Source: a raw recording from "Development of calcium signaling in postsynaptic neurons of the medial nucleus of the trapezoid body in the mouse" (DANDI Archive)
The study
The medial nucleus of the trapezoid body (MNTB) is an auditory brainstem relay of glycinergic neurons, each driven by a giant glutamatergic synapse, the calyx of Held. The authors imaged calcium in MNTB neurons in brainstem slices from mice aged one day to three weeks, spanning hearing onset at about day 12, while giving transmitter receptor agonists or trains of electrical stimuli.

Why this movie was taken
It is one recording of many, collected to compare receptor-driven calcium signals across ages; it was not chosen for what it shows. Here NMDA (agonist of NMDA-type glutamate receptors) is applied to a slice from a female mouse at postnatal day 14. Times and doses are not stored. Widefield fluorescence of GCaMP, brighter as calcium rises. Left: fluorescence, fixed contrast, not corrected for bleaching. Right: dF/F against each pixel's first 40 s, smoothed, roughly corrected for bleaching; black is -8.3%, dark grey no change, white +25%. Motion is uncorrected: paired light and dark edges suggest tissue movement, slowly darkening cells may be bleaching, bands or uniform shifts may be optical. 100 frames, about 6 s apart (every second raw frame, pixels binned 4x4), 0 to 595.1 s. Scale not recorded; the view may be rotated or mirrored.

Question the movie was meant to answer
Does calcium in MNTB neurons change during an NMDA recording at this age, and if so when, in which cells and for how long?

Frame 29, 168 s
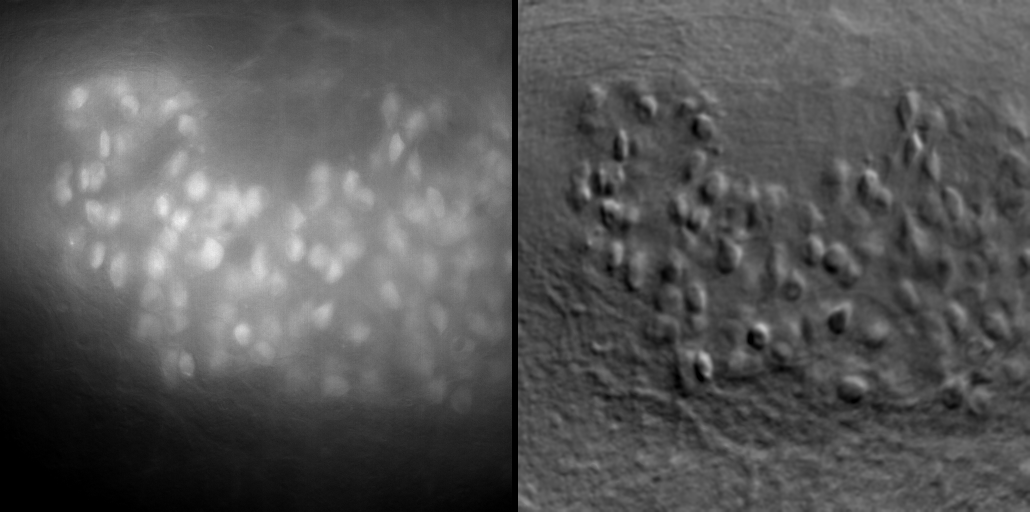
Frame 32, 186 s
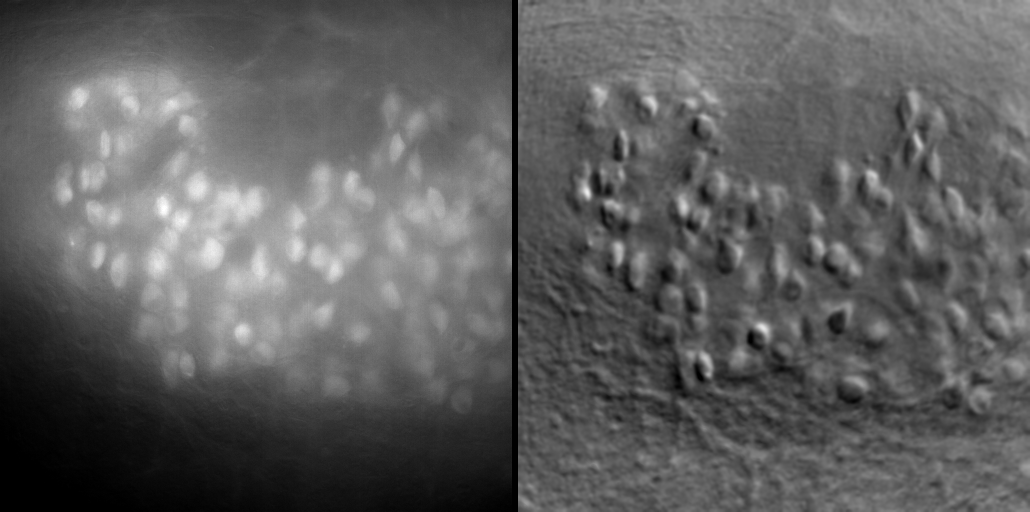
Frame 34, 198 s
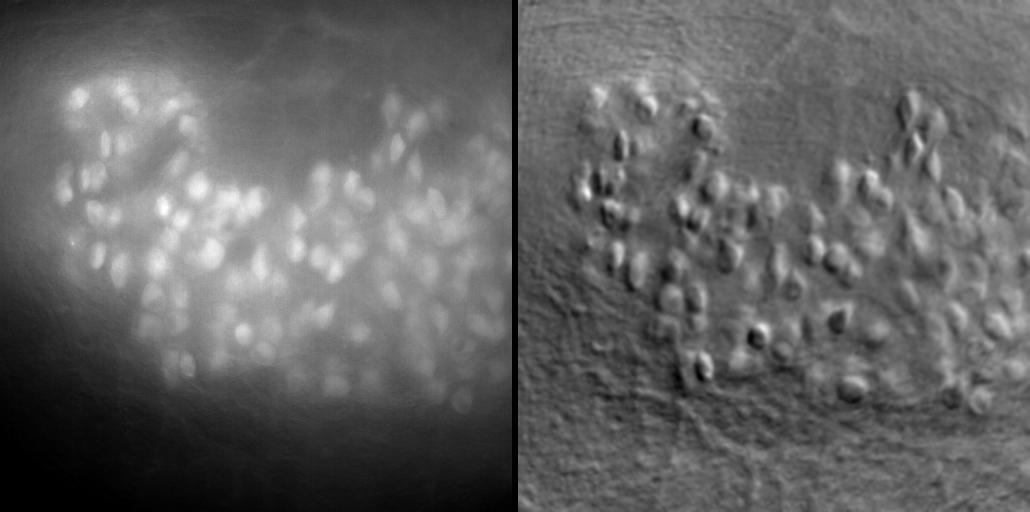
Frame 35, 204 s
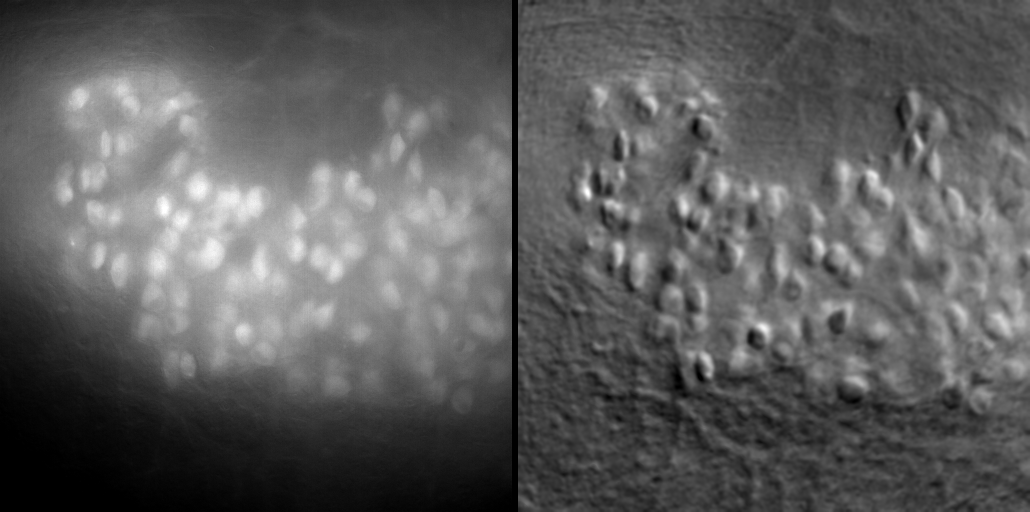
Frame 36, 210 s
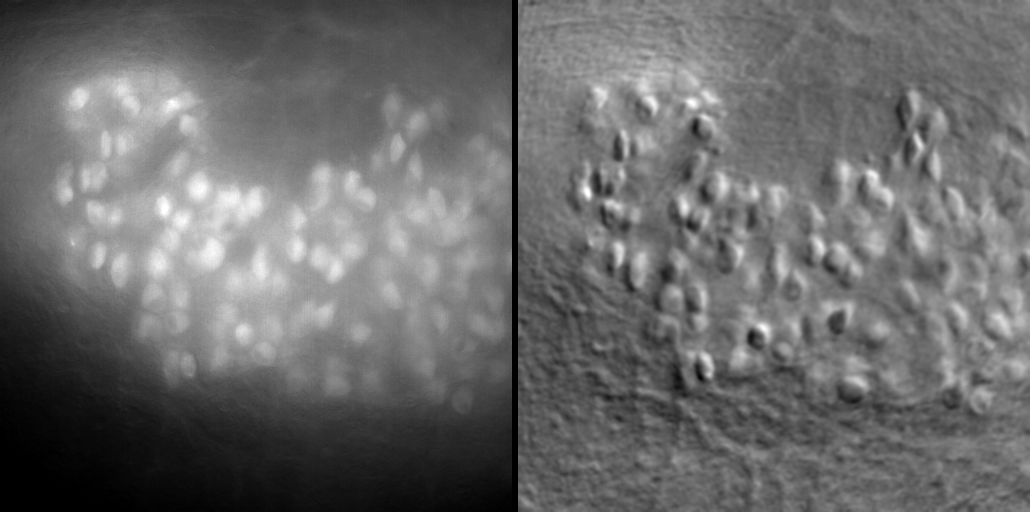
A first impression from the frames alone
A brief signal outside the MNTB precedes the neurons and seems to move along the nucleus. Seen: this tissue lightens between 156 and 168 s, before most somata clearly rise. It peaks near 174 s at the open end and slips back while somata still climb. The tissue outside the curled end is lightest later, at about 210 to 240 s, when the open-end side is already darker. Known: bath NMDA can act on any cell with NMDA receptors, and GCaMP may fill dendrites, axons or other cell types. Inference: a second compartment (neuropil, another neuron type or glia, depending on GCaMP expression) may respond earlier and more briefly than the principal neurons. A change in tissue scattering caused by swelling could also look like this.

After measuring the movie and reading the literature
Tissue around the nucleus brightens before its neurons
In a two-week-old mouse brainstem slice recorded with NMDA, the hazy glow of tissue beside the auditory relay nucleus rises about 24 seconds before a typical neuron inside and fades sooner, but whether this is calcium in other cells is untested, and its apparent travel is two overlapping signals.

What could not be tested comes first. No vehicle, NMDA-blocker or GCaMP-free recording was available and the drug time is not stored, so neither calcium nor NMDA is shown to cause the outside signal. A count of discrete cells, added for this version, also weakens the idea of a separate cell class.

What is seen is diffuse light. GCaMP6f is expressed in GlyT2-lineage cells. After removing a row-dependent flicker, 70 of 70 image blocks more than 60 px outside the MNTB had reached half of their rise by 168 s, against 5 of 468 nuclear blocks. At 240 s, 40 of the 70 had fallen below 0.6 of peak, against 0 of 468. The 62 nuclear objects that passed the filter have a median half-rise of 192 s, about 24 s later, though 14 of them are up by 174 s. Both other P14 NMDA movies show the same order and faster decay of the diffuse light, one with a smaller lead. A P21 movie of uncertain drug drifts; two P7 movies do not show it clearly.

The travel is not supported. Along the top strip an early component lags by only 0-3 s over 512 pixels and weakens toward the curled end, where a late component with the nuclear time course grows. Blur from bright nuclear cells is the simplest source of the latter.

Discrete cells give mixed evidence. In the main movie 2 of 4 outside objects rise at 168 s, but as a group they are not earlier than nuclear ones (p = 0.28). They are earlier in one of three P14 movies (11 of 19 by 174 s against 4 of 34, p = 0.02, uncorrected) and briefer in none. The early light is also a smooth field that does not follow GCaMP brightness.

Processing could contribute. The right panel is dF/F against the first 40 s without background subtraction and with a rough bleaching correction. That affects amplitude and late decay, and my flicker correction changes the level left at 240 s. It cannot easily make a jump within two frames, confined by position and repeated across slices. Widefield imaging does sum light through depth, so the haze cannot be assigned to a layer. Every second raw frame and 4x4 binning limit timing to about 6 s.

I favour earlier calcium in glycinergic processes outside the nucleus, about 40%, over intrinsic optical change (30%) and drug arrival (25%). The paper measures only MNTB somata in the parts read and searched. The nearest opened parallel is striatal neuropil preceding somata by about 2 s. The practical point: background around MNTB has its own earlier time course and can leak into somatic ROIs.

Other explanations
1) Intrinsic optical or autofluorescence change (swelling, scattering, flavoprotein in the green band), about 30%. For: early dF falls smoothly from about 100-114 raw counts at the top to 12-17 at the bottom, not with GCaMP brightness; undershoot and drift in other movies; discrete objects do not share the brevity. Against: a few discrete objects share the onset. Needs a GCaMP-free slice. 
2) Drug reaching outer tissue first, about 25%. For: timing and decay are graded with distance from the nucleus (half-rise medians 168, 168, 180 s for >60, 30-60, 8-30 px in the main movie), though nuclear blur would do the same; somata show a rough 30 s gradient. Against: early onset within 0-3 s along 512 px; arrival alone does not explain the earlier fall. Drug timing is not stored. 
3) Flicker, below 3%: survives correction and repeats; it does alter the measured decay. 
4) Blur from nuclear cells, below 5% for the early part, which precedes most of them; likely for the late part. Light from early cells out of focus or just off field cannot be excluded and is counted under the best explanation. 
5) Movement along the nucleus: not supported. 
6) Shift or focus drift (4-6 px over the movie): small and smooth at onset, unlikely for the diffuse rise, but it does corrupt object traces.

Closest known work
Nearest opened: PMC6338468 (in part): diffuse GCaMP neuropil signal of striatal cholinergic neurons precedes somata by about 2 s and decays faster. Same: order and brevity of widefield haze against somata. Differs: spontaneous, in vivo, same cell population, ten times shorter lag. PMC13679670 (opened): same preparation and drug, somatic MNTB responses only. PMC3430631 (opened in part): slice optical signals from swelling/scattering in hypoxic spreading depolarization, no NMDA or GCaMP. PMC4162373 (opened in part): GlyT2 innervation of mouse LSO and SPN, anatomy only. PMC12019997: abstract only. Left as new: the order and kinetics of diffuse light around the MNTB in NMDA recordings at P14 (3 of 3 movies). Ten searches were used (36 and no further); none of the returned titles or openings described it.

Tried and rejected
Flicker as cause: not supported after row-gain correction. Travel: not supported by lag fit; the template came from x 288-416, so it tests lag, not origin. Texture correlation (r 0.56) not used: confounded by the nuclear light gradient. Hand-picked outside objects gave mixed results, including SNR 1-5 cases (main y18 x338; other2 y20 x100; other3 y345 x465 and y440 x305; other4 y430 x430). First systematic detection: outside earlier in rec_16244293 (p = 0.005) and rec_16244261 (p = 0.03) but drift-contaminated; with baseline-only detection and a drift filter only rec_16244261 remained. The filter was chosen after seeing a check. Outlines were hand-drawn. Left-panel gamma checked (v^1.2). PMC2825610 could not be opened; PMC2825680 was a wrong id.

